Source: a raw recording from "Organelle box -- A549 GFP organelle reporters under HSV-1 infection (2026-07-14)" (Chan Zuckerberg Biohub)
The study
Live A549 human lung adenocarcinoma cells, each well carrying one GFP-tagged organelle marker, were left uninfected or infected with mCherry-tagged herpes simplex virus 1 (HSV-1) at MOI 3 and imaged on a spinning-disk confocal. With this marker, 16 uninfected and 32 infected fields were filmed.

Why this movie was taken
It is one of many fields collected to compare organelles with and without infection; nobody chose it for what it shows. This well received no virus. Four panels show one field: top left, GFP-tagged NCLN, an endoplasmic reticulum marker (maximum projection, which may not span the full cell depth); top right, label-free phase, one plane; bottom left, the viral mCherry channel, one plane; bottom right, Hoechst (DNA), one plane. Scale is 0.351 µm per pixel. There are 7 frames, at 0, 3, 6, 9, 12, 15 and 18 h after virus was added to the infected wells. Cells can move, divide or detach unseen between frames. Fluorescence is reduced in size and shown at fixed contrast with gamma 0.7; the brightest parts can saturate. Bleaching, drift and focus were not corrected.

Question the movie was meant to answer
Without virus, do the ER reporter, cell shape, nuclei and cell number change over 18 h, and if so, how?

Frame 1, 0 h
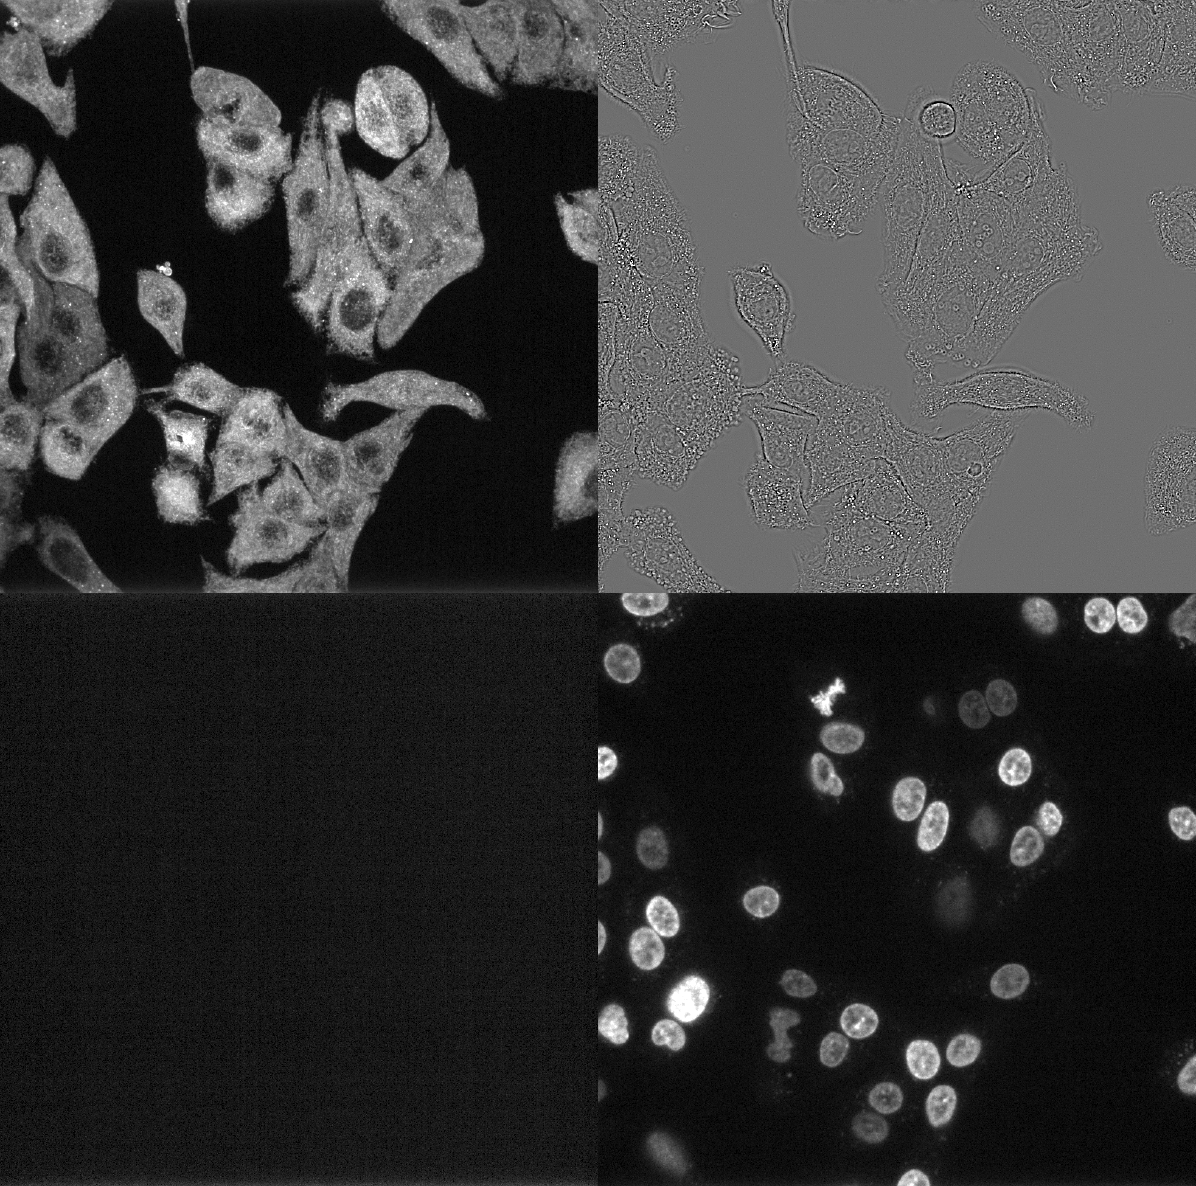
These A549 lung adenocarcinoma cells grow as flat epithelial islands with open substrate between them, so they have room to spread, migrate and divide. The reporter, NCLN (nicalin), is an ER membrane protein; other work places it in a complex that works with the translocon as ribosomes insert multi-spanning membrane proteins. Its GFP signal therefore reports ER distribution and reporter abundance, but not ER function directly. HSV-1 would exploit the ER to make its glycoproteins and would remodel the nucleus, so this virus-free well sets the baseline for growth and ordinary variation.

At 0 h the culture looks healthy and is cycling. The ER extends from around the nuclei to the cell margins, leaving the nuclei as dimmer ovals, and its brightness varies between neighbours, probably through differences in expression and cell thickness. At this scale individual tubules are not resolved. Most nuclei are smooth ovals, but one cell in the upper island has compact, irregular chromosomes, consistent with mitosis before anaphase. Nearby, two closely apposed, ER-bright cells with paired nuclei may be recent daughters. A small refractile sphere beside them holds only a speck of DNA, possibly an apoptotic remnant, and one ER-bright cell lower down has a lobed nucleus. The mCherry channel shows no cellular signal, as expected without virus.

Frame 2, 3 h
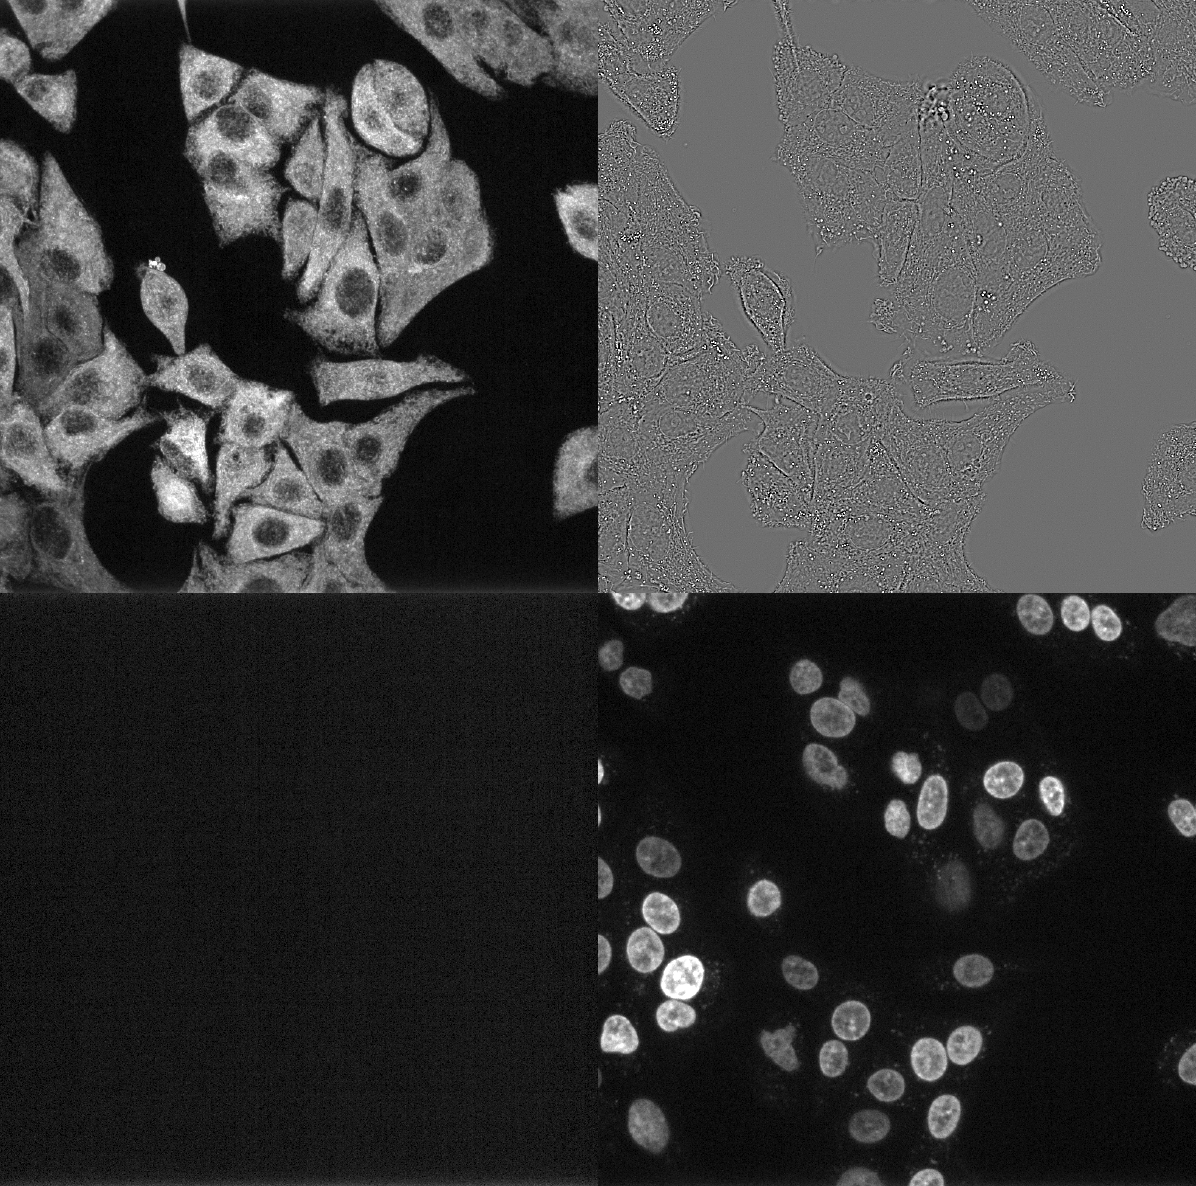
The uninfected culture keeps proliferating. The mitotic cell has divided: two ER-filled cells with separate interphase nuclei now lie in its place, already flattened into the upper island, so NCLN-bearing ER has been shared between the daughters. Two more divisions probably occurred unseen, since a single nucleus in the middle of that island, where its two groups of cells meet, and another in the upper-left cell have each been replaced by two smaller nuclei in two smaller cells. Island edges spread and neighbouring groups make contact, probably by lamellipodial migration.

The small sphere has broken into granules, as a dying remnant would; no DNA shows in it, but Hoechst samples only one plane. The adjacent ER-bright pair stays tightly rounded together while newer daughters have flattened, so my "recent daughters" reading is weaker.

The ER remains distributed throughout cells, but its bright puncta are fewer and nuclear outlines clearer; this could be reorganisation after handling or merely a different focal depth. The mCherry channel remains empty.

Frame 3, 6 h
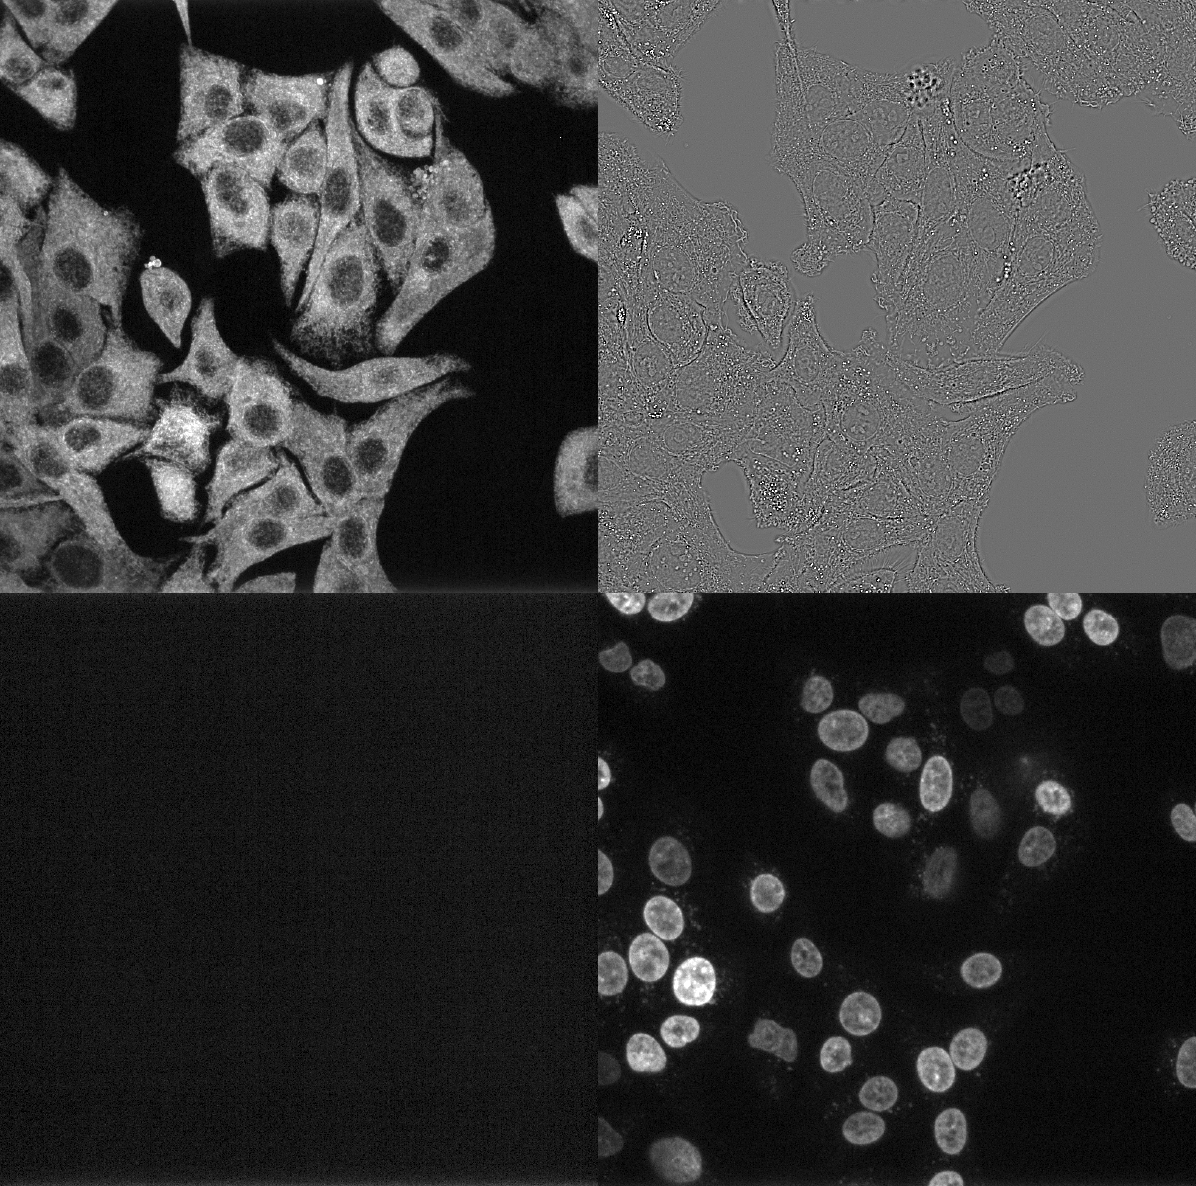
The uninfected culture now loses a cell while the rest keep moving, so some cell death belongs to the baseline. In the right part of the upper island, a cell that had a well-formed nucleus at 3 h has become a cluster of granules and NCLN-bearing vesicles, with only a faint DNA smudge. This fits apoptotic fragmentation, though the trigger and dying steps went unseen. Its neighbours keep smooth nuclei and have remained spread around the remains.

The rounded ER-bright pair above it now contains three bodies and three dim nuclei, so one cell probably divided, although a third could have come from another depth. These nuclei are dim yet as sharply outlined as bright in-focus ones, so they probably hold little Hoechst rather than lying out of plane.

Elsewhere, cells extend into open substrate: the large cell at the island's lower edge spreads a thin fringe with sparse, net-like ER, and the spindle-shaped cell below lengthens by about 10 µm. Overall ER distribution is steady, and the irregular nucleus in its ER-bright cell has become more compact, with only a shallow cleft left between its lobes. mCherry stays empty.

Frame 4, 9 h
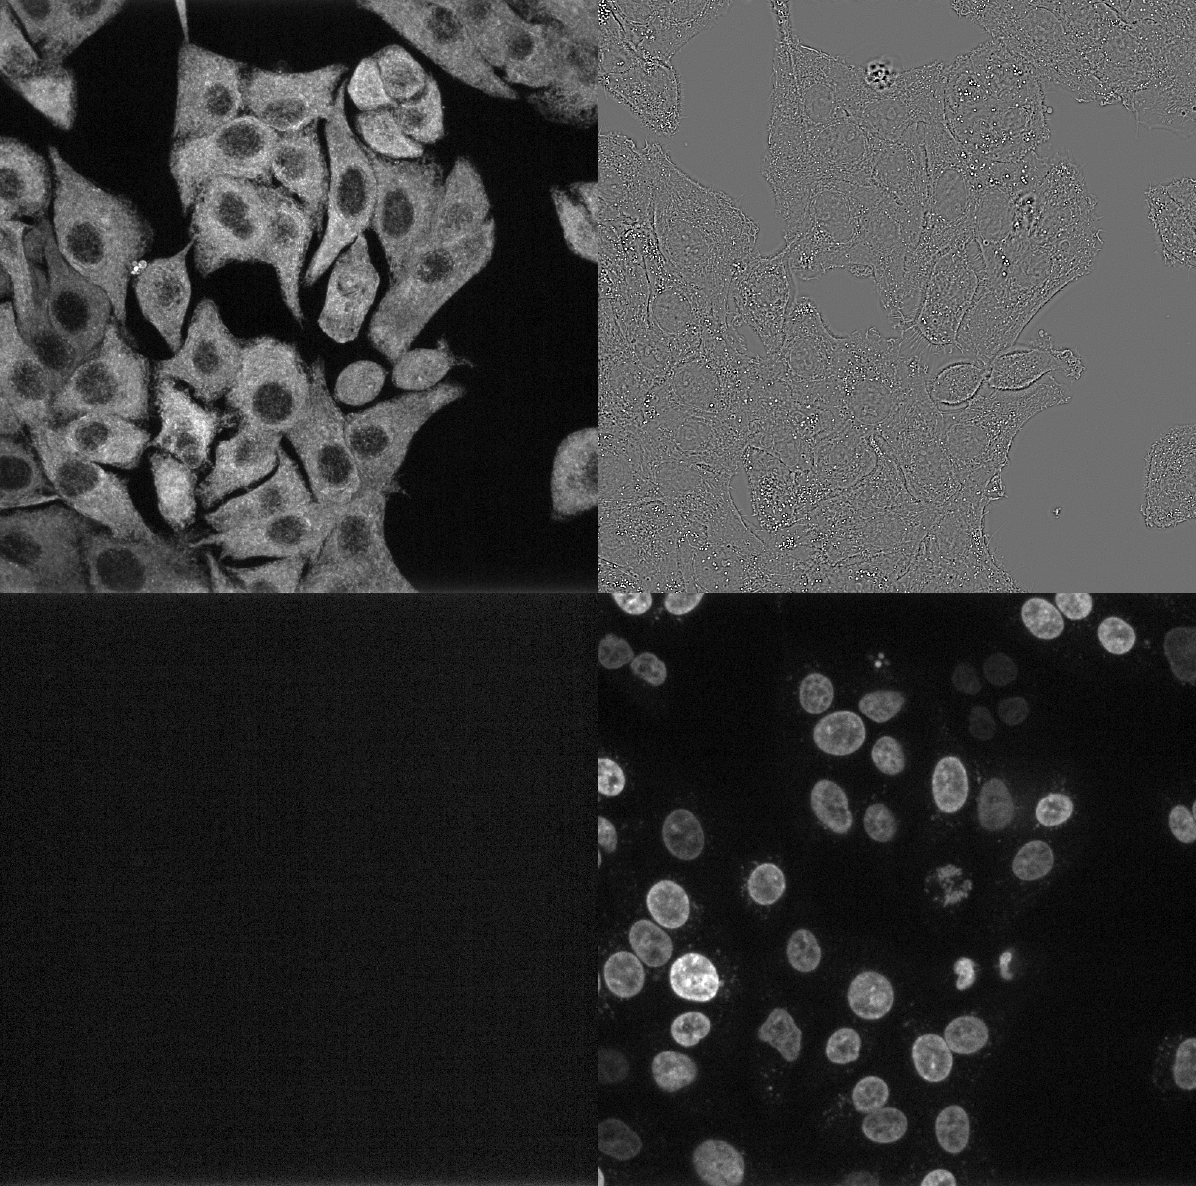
Division now dominates, and two cells show successive mitotic stages. The spindle-shaped cell has become two rounded daughters, each with a small, compact DNA mass and joined at a narrow point, which fits telophase with cytokinesis nearly complete. NCLN fills both, so the ER was shared between them. The large cell at the island's lower edge has withdrawn its thin ER fringe, and its smooth nucleus has given way to scattered, condensed chromosomes. This looks like prometaphase: loss of the nucleus's clear dark oval in the ER signal suggests envelope breakdown, and reduced adhesion probably drove the retraction.

The rounded ER-bright cluster now holds four bodies and four dim nuclei, which strengthens the case for proliferation there. The irregular nucleus remains a single compact mass, so its early dumbbell form has not led to separation, and its cell is less ER-bright, perhaps from spreading.

The fragmented upper remnant has shifted about 15 µm along the island's edge and shows condensed DNA specks, which strengthens the case for an apoptotic body lying loosely on the cells. The second remnant has shrunk. mCherry stays empty.

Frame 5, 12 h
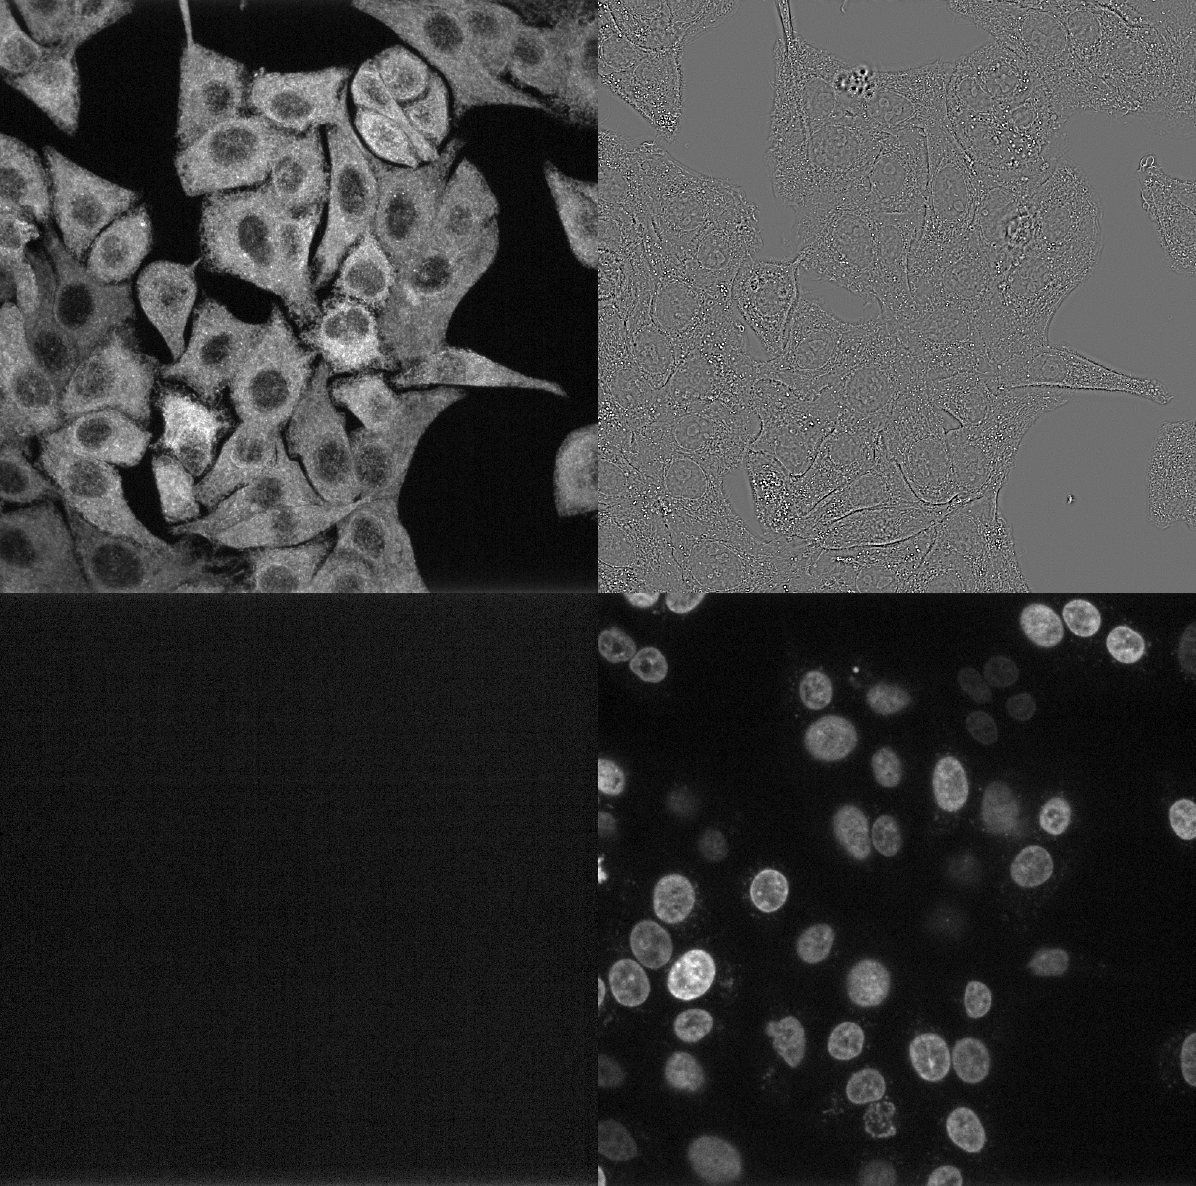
The uninfected culture completes the divisions caught at 9 h and then respreads. The cell I read as prometaphase has become two ER-bright daughters, each with ER massed around a single nucleus. Their nuclei are faint and blurred, as their mother's already was while spread, so this spot probably lies above the Hoechst plane whether or not the daughters are still tall. The two telophase daughters have separated, formed interphase nuclei and flattened: one stretches along the open substrate, while the other fits among its neighbours. Rebuilt adhesions and lamellipodia probably drive this, and it helps join the upper and lower islands.

A cell on the left island's free edge also divided unseen, its single nucleus replaced by two dim ones. At the left margin of the field, condensed DNA only partly in view suggests another mitosis. In the lower island, one nucleus now has coarse, clumped chromatin while its cell stays spread, which suggests prophase, though early apoptosis could look similar.

The rounded cluster stays at four bodies and four nuclei. The cell with the irregular nucleus is ER-bright again, so its earlier dimming was not a lasting loss. mCherry stays empty.

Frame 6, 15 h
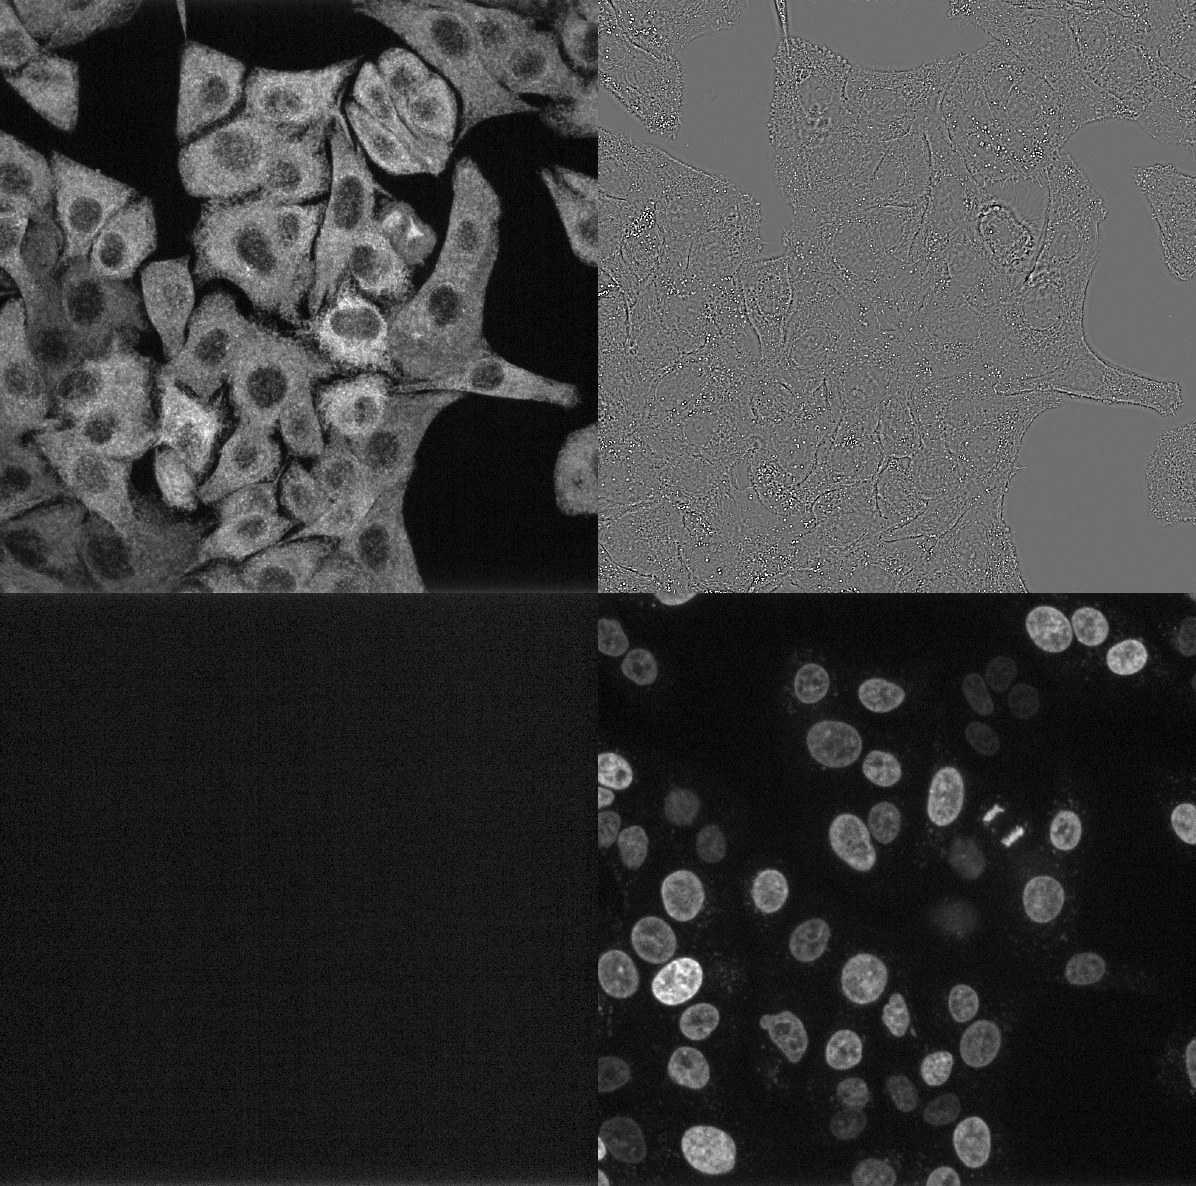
Proliferation continues, and the movie now catches chromosome segregation directly. In the right part of the upper island, a cell that was spread at 12 h has rounded up, and its single nucleus has become two parallel bars of condensed DNA, so it is in anaphase. NCLN shows two bright patches, one over a chromosome set and one just inside the other. In other cells the spindle region is largely cleared of ER, which packs around it (PMC9066052), so the projected patches are probably ER stacked above or below the spindle. The cell's withdrawal, together with elongation of the cells along the free edge, has opened a gap there, more likely local retreat than injury.

In the lower island, three nuclei, including the clumped one, have been replaced by six smaller ones in smaller cells. Three divisions probably finished unseen, which supports prophase over apoptosis. Exact pairings are uncertain, although a DNA fragment between two of the nuclei could be the remains of a chromatin bridge between sisters, or a micronucleus.

The rounded cluster keeps four nuclei but its bodies are flatter, and the irregular nucleus remains uneven. The upper remnant persists only as faint, out-of-focus granules, probably carried further across the island. Elsewhere ER distribution is steady, and mCherry stays empty.

